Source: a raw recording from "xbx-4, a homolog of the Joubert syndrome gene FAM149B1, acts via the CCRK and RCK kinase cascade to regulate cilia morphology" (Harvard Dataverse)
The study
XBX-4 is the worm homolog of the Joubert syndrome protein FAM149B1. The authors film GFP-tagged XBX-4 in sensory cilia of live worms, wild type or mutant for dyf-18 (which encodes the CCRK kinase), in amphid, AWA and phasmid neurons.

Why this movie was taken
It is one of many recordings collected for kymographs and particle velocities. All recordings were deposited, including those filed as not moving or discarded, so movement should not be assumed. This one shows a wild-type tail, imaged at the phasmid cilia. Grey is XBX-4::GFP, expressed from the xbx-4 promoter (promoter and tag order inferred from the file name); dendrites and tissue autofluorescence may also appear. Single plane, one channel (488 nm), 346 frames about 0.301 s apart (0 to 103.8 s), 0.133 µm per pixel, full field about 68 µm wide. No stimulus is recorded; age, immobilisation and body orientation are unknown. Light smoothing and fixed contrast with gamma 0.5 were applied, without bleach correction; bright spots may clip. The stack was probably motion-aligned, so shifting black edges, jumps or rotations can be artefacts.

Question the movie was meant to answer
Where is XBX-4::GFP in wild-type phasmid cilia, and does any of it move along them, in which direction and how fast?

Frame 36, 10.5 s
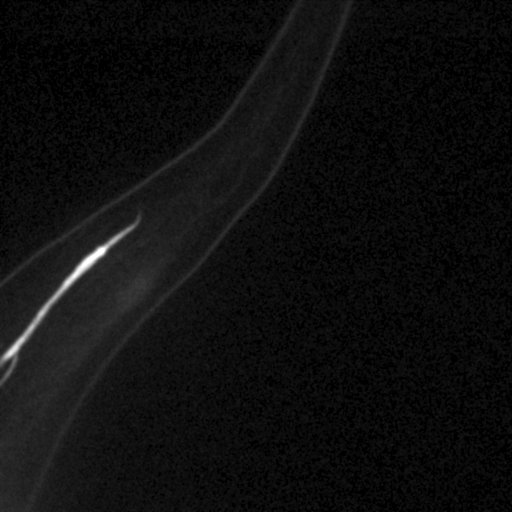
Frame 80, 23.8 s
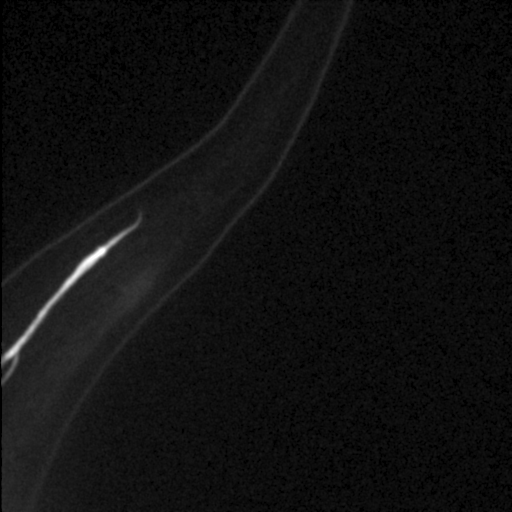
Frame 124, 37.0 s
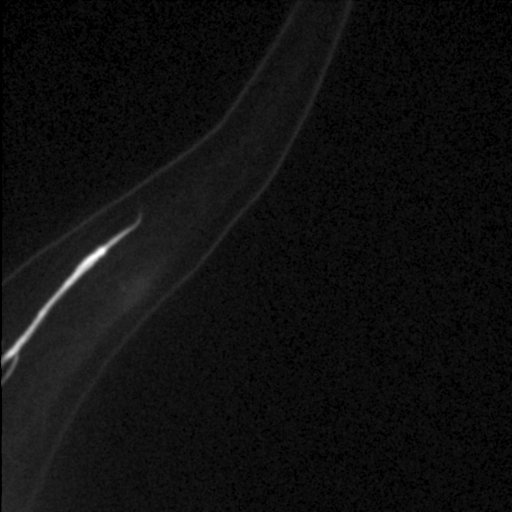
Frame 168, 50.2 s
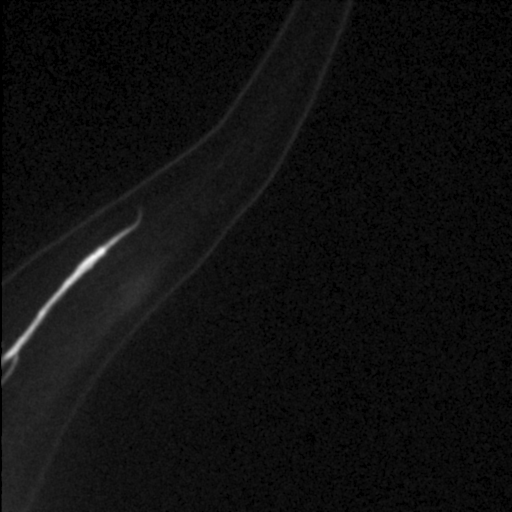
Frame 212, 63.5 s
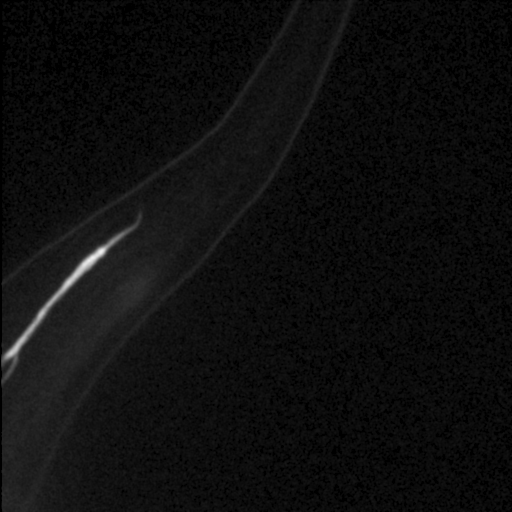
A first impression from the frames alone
A small XBX-4 fraction moves outward and speeds up along the probable cilium. The frame-by-frame analysis in the notes found small brightness changes, a few percent of the local label, advancing from knob to hook. They moved at about 0.7 µm/s in the first 2-3 µm and 1.1-1.2 µm/s further out, in most intervals. The contact sheets alone cannot show this. Published phasmid IFT speeds up in a similar way. In other worm cilia, kinesin-II and OSM-3 share the middle segment and OSM-3 alone drives the distal segment. Inference: a Joubert-protein homolog rides outward trains through the motor hand-over as a minor cargo, rather than only sitting at the base. No train component is labelled.

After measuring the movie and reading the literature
Joubert-protein relative speeds outward in one worm cilium
In one wild-type worm tail movie out of four examined, a small part of the XBX-4 protein travels outward along the cilium at about 0.7-0.8 µm/s near the base and about 1.2 µm/s further out, much as ordinary ciliary cargo does; the other three show outward movement but no secure speed-up.

The speed-up is seen in one of four wild-type movies, and two things were not tested: whether the moving XBX-4 is on transport trains, and which motors carry it.

The phasmid cilium here is a faint process about 7 µm long, from a bright knob, probably the ciliary base, to a hooked tip. Most XBX-4::GFP sits in the dendrite and knob. A small part moves outward. Brightness changes at one position reappear further out after a delay, at 0.7 µm/s in the first 2.4 µm and about 1.2 µm/s in three windows beyond it. Correlations are 0.09-0.14, against at most 0.037 in time-scrambled data and 0.025 beside the process. The result does not depend on re-registration or strip width and holds in both halves of the movie. A two-segment test gives 0.80 and 1.20 µm/s (P 0.994). The moving part is about 2% of the local label.

The evidence has limits. With a slower baseline filter the outer interval becomes 0.2-1.35 (P 0.92). Single 10 s blocks are noisy, the basal part is lost in the last third, and inward peaks also exceed the null. Constant-speed simulated trains made no false step, but their signal was stronger than the real one. Single-plane projection could slow the basal part if it tilts steeply, which looks unlikely but was not measured.

Each of three other wild-type movies has outward movement, in three of five processes; 207 left is mainly inward. None establishes the speed-up: 207 right leans toward it, 195 is flat and 226 upper leans the other way. In one of two dyf-18 movies, outward movement is strong, at 0.2-0.3 µm/s and slower further out; the other shows none resolvable. No conclusion about the mutant is drawn.

The simplest reading is ordinary intraflagellar transport. The nearest paper opened reports DYF-11 at 0.74 then 1.15 µm/s (PMC2268012), and a phasmid cargo rises from about 0.5 to over 1 µm/s (PMC9300729). Phasmid trains accelerate beyond the transition zone, where kinesin-II gives way to OSM-3 (PMC11043347). Association with trains is inferred from speed alone, and leaving the transition zone cannot be separated from motor hand-over.

The deposit was made to show and measure XBX-4 movement, so movement is the authors' subject. The paper could not be opened. What may remain is a position-dependent XBX-4 speed in one animal. The deciding test is segment-wise velocity across all deposited wild-type recordings, with an IFT-B marker and motor mutants.

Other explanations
1. Residual motion, focus or alignment artefact as the source of the outward signal. Against: off-process and cuticle lines are flat and the result stands without re-registration. The dendrite line is marginal (0.032). Common-mode flicker (sd about 0.026) sits at zero lag. 3%.
2. Speed-up from single-plane projection: a basal part tilted out of plane looks slow. Against: it would need about a 54 degree tilt over about 2.5 µm while the process stays sharp (geometry, inference). Not measured. 8%.
3. Speed-up produced by averaging weak, noisy correlations or by common mode in the dim outer part. For: wide block intervals and filter dependence. Against: simulated constant-speed trains gave no step, but at higher signal than the data. 15%.
4. Two overlapping PHA/PHB cilia weigh differently in the two windows. Not testable here. 8%.
5. Real rise, but from leaving the transition zone rather than from hand-over. For: kinesin-II goes from about 0.1 to 0.35 µm/s across the transition zone and rises after about 1 µm (PMC11043347). Not excluded; this shares the 0.65 with the hand-over reading.

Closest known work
Nearest: PMC2268012 (opened): DYF-11::GFP moves both ways in amphid and phasmid cilia, outward at 0.74 µm/s in middle and 1.15 in distal segments. Same speeds and order; differs in protein (IFT-B-like) and the figure is from amphid cilia.
- PMC9300729 (passages read): OCR-2 velocity about 0.5 µm/s near the transition zone, rising to over 1 µm/s. Same shape; membrane channel, single molecules.
- PMC11043347 (passages read): kinesin-II, OSM-3, IFT-dynein and tubulin in phasmid cilia; acceleration beyond the transition zone and a hand-over zone. No XBX-4 noted in what was read.
- PMC13126320 (opened) and PMC9391949 (passages): XBX-4 behaviour and kinase background; no XBX-4 transport speed in what was read.
- PMC8692433 (source): could not be opened.
Left as possibly new: position-dependent XBX-4 speed in a phasmid cilium, 1 of 4 movies, unless the source already reports it.

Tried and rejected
- Trace over dendrite plus cilium ended short of the hook tip and was redone.
- Direction-filtered images rejected as evidence, since they draw slanted streaks from noise too.
- Antisymmetric local correlation unstable where inward and outward movement balance.
- Replication of the step in 195, 226 and 207 not achieved.
- Curved streaks in 195 and 207 right look like acceleration by eye but the measured test does not establish it, so they are not counted.
- Dyf-18_185: final frames jump, cut to 170, nothing consistent.
- Dyf-18 slowing: one usable movie with jumps and unmatched geometry; not claimed.
- Not run: noise-matched constant-speed simulation; measurement of out-of-plane tilt.

